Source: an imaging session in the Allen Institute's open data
# Between the pictures: deep visual cortex rings at rest and carries a trace of the picture during running

A mouse watches familiar photographs flash on a screen, with nothing to earn by attending to them. For two-thirds of each cycle the screen is blank. In this patch of deep primary visual cortex, those blanks are busy. About a third of the excitatory neurons are most active after the picture has gone, and they produce more than half of all the activity.

What fills the blank depends on what the mouse is doing. When it runs, the disappearance of a picture releases activity that still identifies the picture. When it sits, that activity is weak, and three of the eight pictures set the tissue ringing at about four beats per second. When the ringing is strongest, the cells are nearly silent between beats. In the seconds after a run ends there is a further condition, in which background activity falls quiet while the picture-driven cells keep answering.

## The circuit and the experiment

Primary visual cortex receives the retina's signals through the thalamus. Its deeper excitatory neurons combine that input with local and long-range input, and many send the result to other cortical areas and to structures below the cortex. The cells here lay 375 µm down, probably in upper layer 5 or at its border with layer 4.

The mouse was a five-month-old female whose excitatory neurons made the calcium indicator GCaMP6f. A two-photon microscope followed 175 cells in one plane, 31 times a second. "Activity" below means the summed size of a cell's calcium events, an indirect measure that favours bursts over single spikes. The neuropil, the mesh of axons and dendrites between cell bodies, gave a second, pooled signal.

The mouse had been trained to lick when a repeating picture changed, and had met these eight pictures in 21 earlier sessions. On this day the water spout was withdrawn. For an hour, pictures appeared for 250 ms with 500 ms of grey between them. The picture changed 354 times, and 206 flashes were omitted. Five minutes of steady grey came before and after, and a short film closed the session.

The mouse alternated sharply between two states. It sat still for 63% of the flashes and ran for 33%, typically at 41 cm/s, in 59 bouts spread through the hour. All measurements below come from this one session. Other work is marked as such, and the mechanisms are proposals.

## A third of the cells prefer the blank

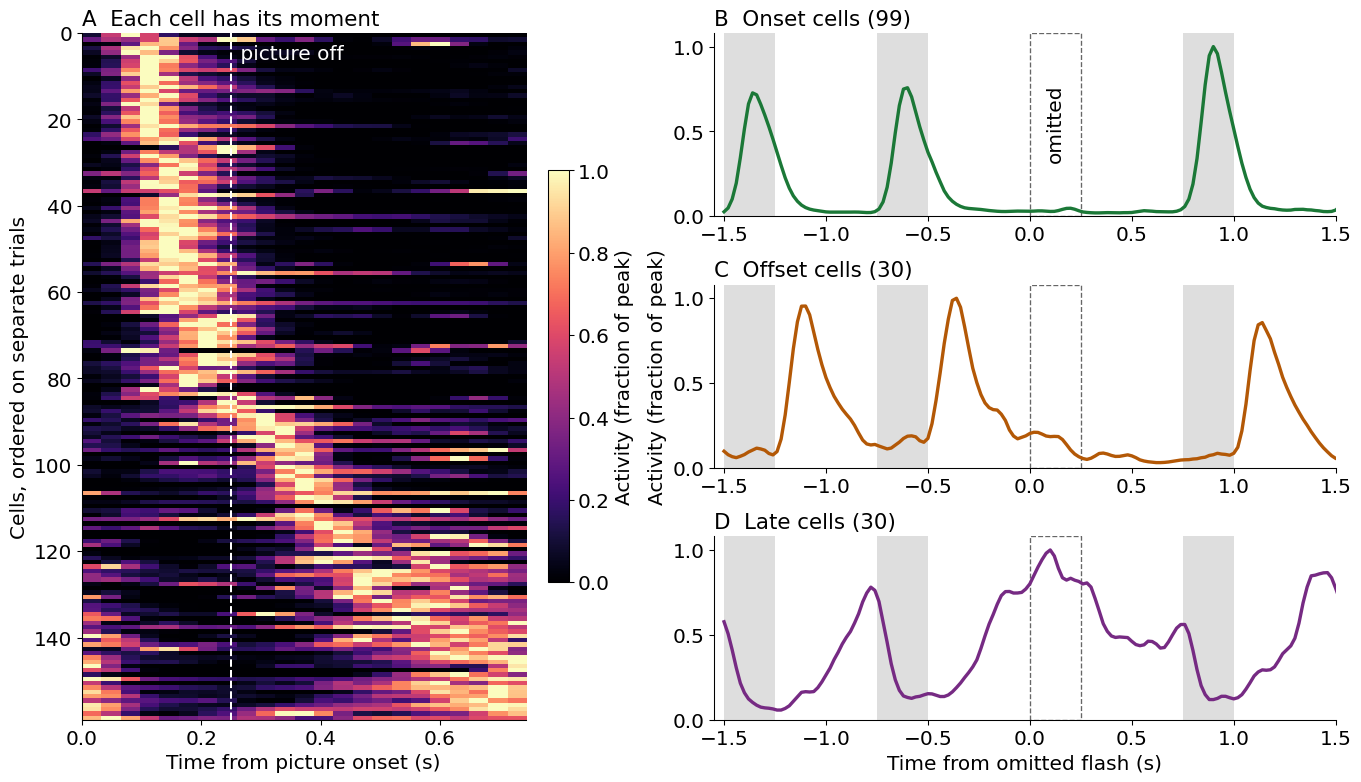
Of the 175 cells, 159 kept time with the flashes more closely than chance allows. Their preferred moments covered the whole cycle (panel A) and can be divided into three groups. Panels B to D show each group around an omission of its best picture, with flashes shaded.

Ninety-nine **onset cells** responded to the picture's arrival, typically peaking at 145 ms. They were selective: for 58 of them, no second picture gave even half the best response. They were also sparing. The typical onset cell produced a detectable event on only 14% of the flashes of its best picture.

Thirty **offset cells** peaked about 170 ms after the picture vanished. Thirteen of them favoured a single picture by the same standard. While its best picture was on the screen, the typical offset cell had only about 15% of the activity it showed just afterwards.

Thirty **late cells** climbed through the gap and were cut off by the next flash. They cared least about which picture was showing, with at most a third favouring a single one.

Offset and late cells together made up 34% of the population and produced 59% of its activity during the hour, or 51% under a stricter correction for stray neuropil light. They included 12 of the 15 busiest cells, and those 15 supplied half of all activity. The groups are divisions of a continuum, but they are repeatable: 85% of cells fell in the same group in two separate sets of trials.

The simplest account is that each picture excites a few cells and inhibits many. An offset cell may rebound from that inhibition. It may also simply see the return to grey as a stimulus, because a dark patch turning grey is a local brightening.

## At rest, three pictures make the tissue ring

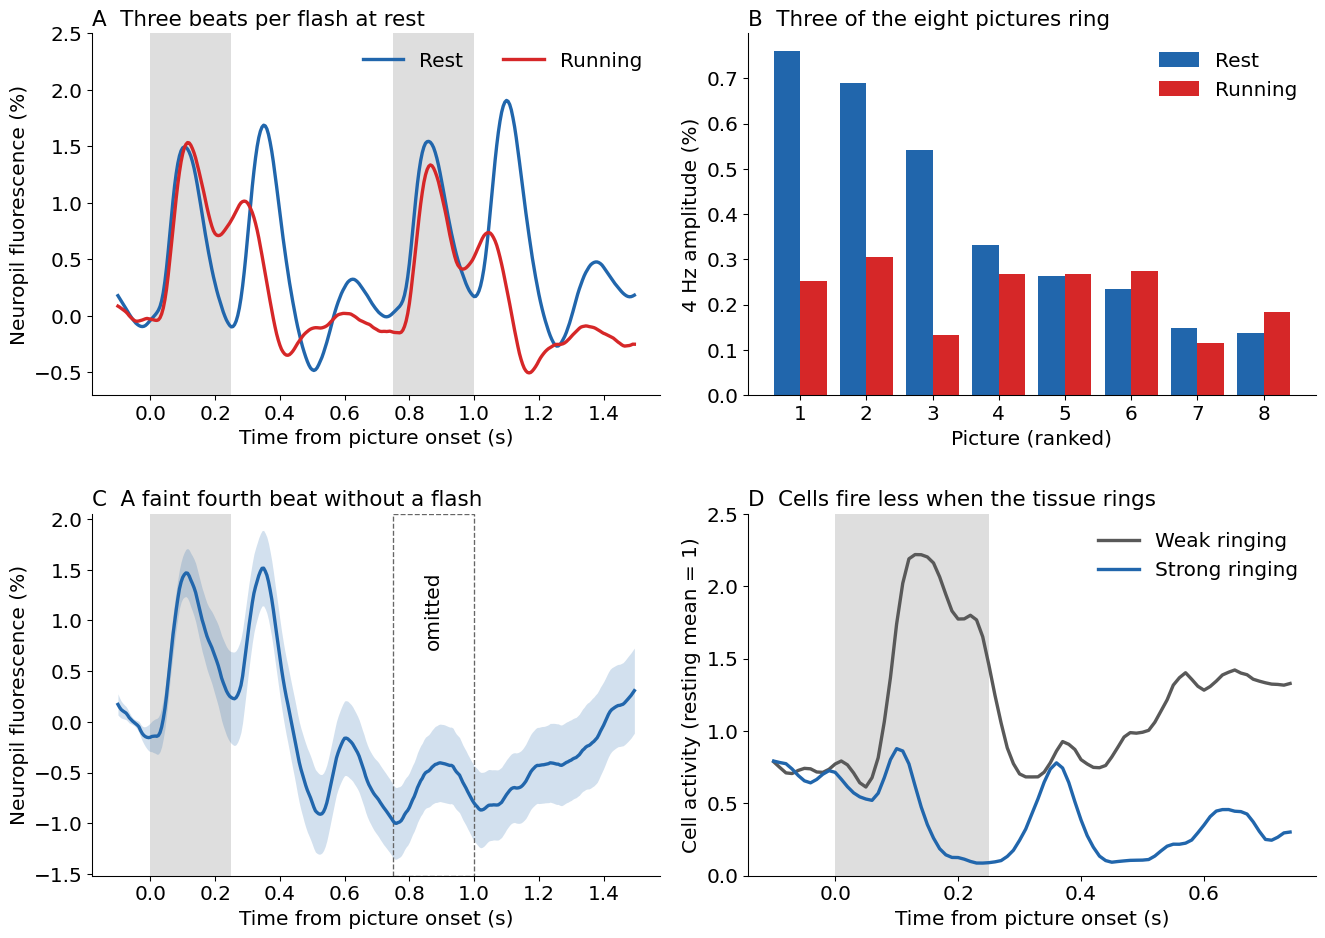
In the resting mouse, three of the pictures drew three beats from the neuropil for each flash, at about 105, 350 and 625 ms (panel A). The 4 Hz component had an amplitude of 0.67% of baseline fluorescence for these pictures and 0.20% for the other five. The same three stood out in separate sets of trials and in each third of the hour. Running reduced their ringing to 0.19%, erasing the difference between the two sets (panel B).

The rhythm followed arousal even without movement. Its amplitude was 0.84% when the resting pupil was smallest and 0.49% when it was widest. It needed no build-up, being strongest on the first flash of a picture. Sideways movement of the brain was far too small to explain it. A steady 2 Hz flicker, probably from the instrument, ran through the whole recording, but it kept no time with the flashes and the ringing was the same with or without it.

A 250 ms flash lasts exactly one cycle at 4 Hz, so the first two beats could be ordinary responses to onset and offset. The third beat, however, comes when nothing changes on the screen. When the next flash was omitted, a faint fourth beat followed at about 900 ms (panel C), although this rests on only 51 omissions. The tissue behaves like a heavily damped oscillator that the flashes happen to strike in time.

Strong ringing went with quiet cells. For the same pictures and similar pupil size, cells produced only 26% as much activity on the most strongly ringing third of flashes as on the weakest third (panel D). Their response began at the usual time, collapsed while the picture was still on, and returned in brief pulses on the beats. The size of this effect is uncertain, because neuropil light leaks into cell signals. The figure was 43% with the stricter correction, and about 70% when ringing was judged from the preceding flash. The direction was always the same.

Other work has found that familiar stimuli evoke oscillations near 5 Hz in mouse visual cortex, together with reduced firing (Gao, Lim and Chubykin, 2021), and that 3–5 Hz oscillations of membrane potential reduce responsiveness (Einstein and colleagues, 2017). This is plausibly the same phenomenon, although earlier reports found it in aroused or moving mice too. Familiarity cannot be the whole explanation here, since all eight pictures were familiar. My guess is that three of them deliver a particularly abrupt input to this part of the visual field, starting cycles of inhibition and rebound between thalamus and cortex.

## Running carries a trace of the picture into the gap

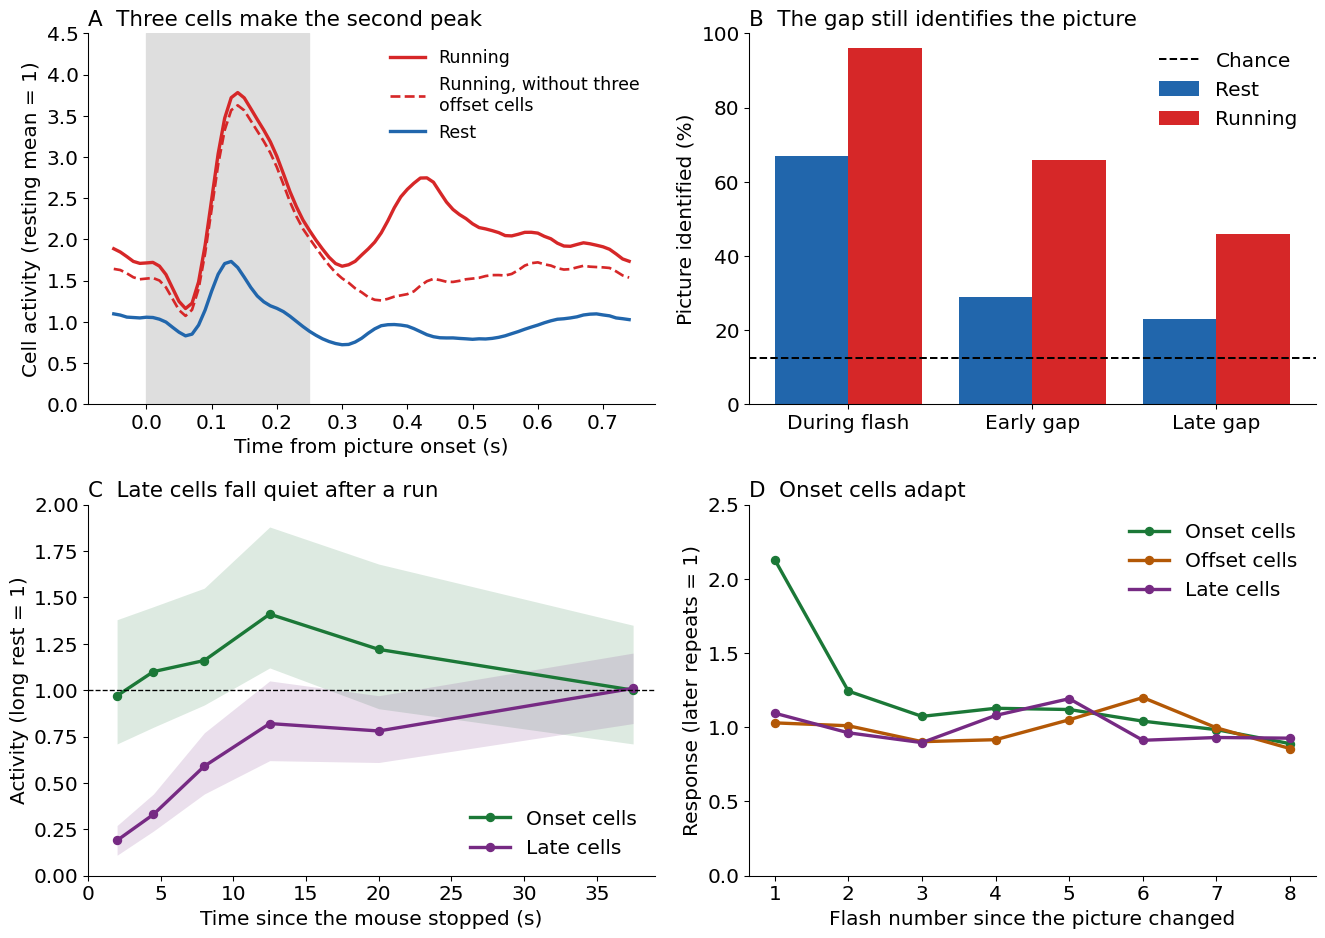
Running raised total activity 2.2-fold, and that of the typical cell 1.4-fold. Sixty-nine cells were reliably more active during running, and 30 were reliably less so. Offset cells gained 3.8-fold, against 2.6-fold for onset cells and 1.6-fold for late cells, and a second population peak appeared at about 420 ms (panel A). That peak was the work of three offset cells, all preferring the same picture, which supplied two-thirds of their group's running response. Without the three strongest cells of each group, the peak disappeared and the gains were more alike, at 2.2, 1.9 and 1.5.

The added activity was informative (panel B). During a single flash, the population identified which of the eight pictures was showing on 96% of test trials in the running mouse and 67% at rest, where chance is 12.5%. Early in the gap the figures were 66% and 29%. This information was widely shared, since the running figure was still 60% without the three dominant offset cells. In the last 200 ms before the next flash the figures were 46% and 23%. When a flash was omitted during running, the preceding picture could be identified on 27 of 59 occasions from activity 0.5 to 0.9 s after it had vanished. That trace then faded. The gap pattern was largely a different pattern from the onset response: a readout tuned to the flash scored only 30% in the gap.

Onset and offset cells appear to follow different aspects of state. At rest, onset responses grew about 1.8-fold from the smallest pupils to the widest, while offset responses hardly changed. Between running and resting flashes with similar pupils, the onset gain fell to 1.3 but the offset gain remained about 3. Few flashes allow this comparison, because it must leave out the unusual seconds after a run. Arousal may thus explain much of the onset cells' gain, while the offset cells seem tied more closely to locomotion.

The eye also wandered about three times as widely at rest, and eye position mattered to 59 of the 99 onset cells. Yet the running gains, and the better identification of pictures, survived when eye position was matched.

Other work shows that running strengthens visual responses and recruits several classes of inhibitory neuron in ways that depend on the visual context (Pakan and colleagues, 2016). Here running also raised activity on steady grey. Compared with rest in the opening grey period, activity was 1.3 times as high during running in that period and 1.9 times as high in the closing one. Running may therefore add a drive of its own as well as amplifying visual input. If it holds cells nearer threshold and prevents the silent phases of the rhythm, a weak offset input could become a burst. The gap code is probably a sensory after-effect, and nothing here shows that the mouse uses it as a memory.

## After a run, the background falls quiet

Stopping did not simply return the circuit to rest. In the first five seconds after a run, across 55 stops, late cells had only 26% of the activity they showed in prolonged rest. Twenty-seven of the 30 were affected. They were halfway back after 6 to 10 s and had recovered by about half a minute (panel C above). The neuropil dimmed by about 2% and recovered over a similar period.

The lull reached other cells too. Offset responses fell to about three-quarters, and the onset cells' sparse activity late in the gap fell to about 40%. Yet onset cells kept their usual resting response to the pictures, which argues against a loss of focus or a general loss of signal. Pupil size does not explain the drop, since late cells still fell to 24% at matched pupil sizes. Nor does the shift of gaze that came with stopping, or each cell's own fatigue. Nine late cells were no more active during running than at rest, and eight of them also fell quiet.

For several seconds, then, the circuit answers pictures against an unusually silent background. One possible cause is that the excitation accompanying movement ends at once, while an accompanying inhibition or neuromodulatory brake wears off slowly. That is a guess, since no inhibitory cells were recorded.

## Repetition weakens onset responses and spares the gap

Onset cells responded 2.1 times as strongly to the first flash of their best picture as to the fifth and later flashes, counting each cell equally (95% interval 1.8 to 2.5). For their summed activity the figure was 1.7. Most of the drop was complete by the second flash (panel D above). A single omission, which lengthened the blank from 0.5 to 1.25 s, restored the response to 1.6 times the adapted level. A measure restricted to large, neuropil-corrected transients gave a smaller first-flash advantage of 1.5, mainly during running.

Offset and late cells showed no overall decline, with first-flash ratios close to 1. At rest, offset cells actually responded about half as strongly to the first flash of their best picture as to later ones. Onset cells therefore mark a change of picture, even with no reward at stake, while offset cells keep reporting which picture is being repeated.

Depressing synapses have been proposed as the short-term memory for this task (Hu and colleagues, 2021), and the quick loss and recovery of onset responses fit that idea. Offset cells may escape because the inhibition that a picture recruits adapts along with their excitation.

Change over the hour was modest. Between the first and last twenty minutes, activity during running held steady, while activity at rest fell by 21% and ringing by about a quarter. Nearly half of the fall in activity arose because later rests more often came just after a run. Onset cells kept their best picture between half-hours as often as between interleaved trials, about 70% of the time.

## The late cells are the most spontaneously active

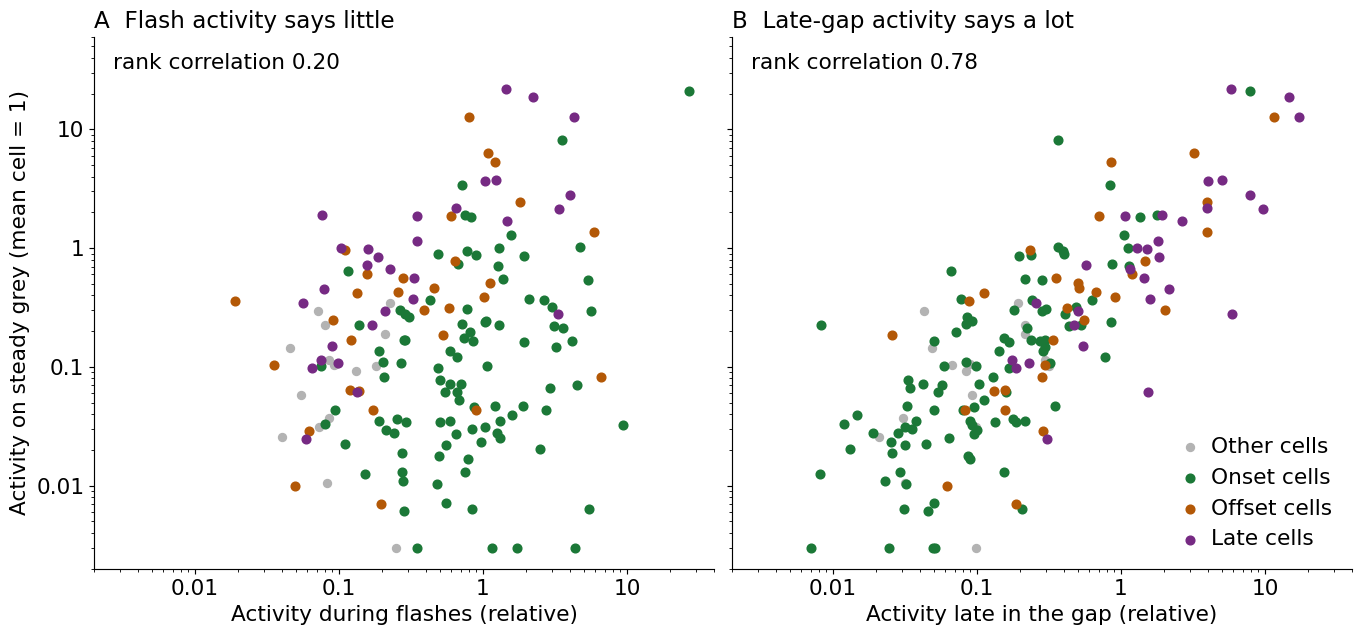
On steady grey, two-thirds of which the mouse spent running, the typical late cell produced 6.8 events a minute, the typical offset cell 3.0 and the typical onset cell 1.1. Just six cells supplied half of all grey-screen activity. A cell's activity during flashes said little about its activity on steady grey (rank correlation 0.20, panel A), whereas its activity late in the gap predicted it well (0.78, panel B). Within half a second of a picture's disappearance, the circuit is already returning to its spontaneous cast of cells.

This explains much of what looks like anticipation. Each flash cut late cells to about a third of their grey-screen level, and their climb through the gap is largely a recovery. When a flash was omitted, they carried on. Twenty cells, 15 of them late cells, were more active during an omission than during the preceding flash. Only seven of the 175 rose reliably above the level they had reached just before the flash was due. Electrical recordings in this task likewise found that visual cortex ramps through an omission without a distinct response to it (Nitzan and Buzsáki, 2025).

Recovery is not quite the whole story. During omissions, late cells overshot their grey-screen level, by 1.4-fold at rest and 2.0-fold during running. A rebound from inhibition would do this, but a small contribution from expectation cannot be excluded.

The film shifted the balance towards the onset cells. Late cells' share of activity fell from 46% on grey to under 20%. The film reliably drove 144 cells, including 14 of the 16 that had not kept time with the flashes, so those cells were not blind.

## Some partnerships need a picture

Cells fluctuated together only weakly from flash to flash. Among pairs more than 30 µm apart, the mean correlation was 0.065 at rest and 0.036 during running. Much of this may be shared background light, since a thorough correction for it left only 0.019 and 0.014.

Onset cells with the same best picture were twice as correlated at rest as those with different ones, 0.12 against 0.06. They lay no closer together, and their partnership survived allowance for eye position, pupil and ringing. It showed mainly when their own picture was flashing, at 0.22 against 0.07 for the other pictures. On steady grey it vanished, with both kinds of pair at 0.018. Late cells, by contrast, stayed about twice as correlated as the average pair even on grey (0.045 against 0.022).

Across all pairs, grey-screen correlations bore some resemblance to the resting flash-to-flash correlations (0.32) and almost none to similarity of tuning (0.04). There was thus no sign that the blank screen replays the picture groups, although onset cells fired so rarely there that weak replay could be missed. The onset groups probably share a visual input that varies from flash to flash, while late cells share an ongoing internal drive.

## What remains open

One mouse cannot show whether training created the ringing or the offset responses, or whether either would persist if it were working for water. Mice of this genotype occasionally have epileptiform activity (Steinmetz and colleagues, 2017). The frequent, very large events that mark it were not seen here, although they often spare visual cortex. The ringing depended on picture and state, but there was no electrical recording to confirm its nature.

The most direct next test would be to vary the length of the flash. A true oscillation should keep its quarter-second spacing, whereas an offset response should move with the end of the picture.

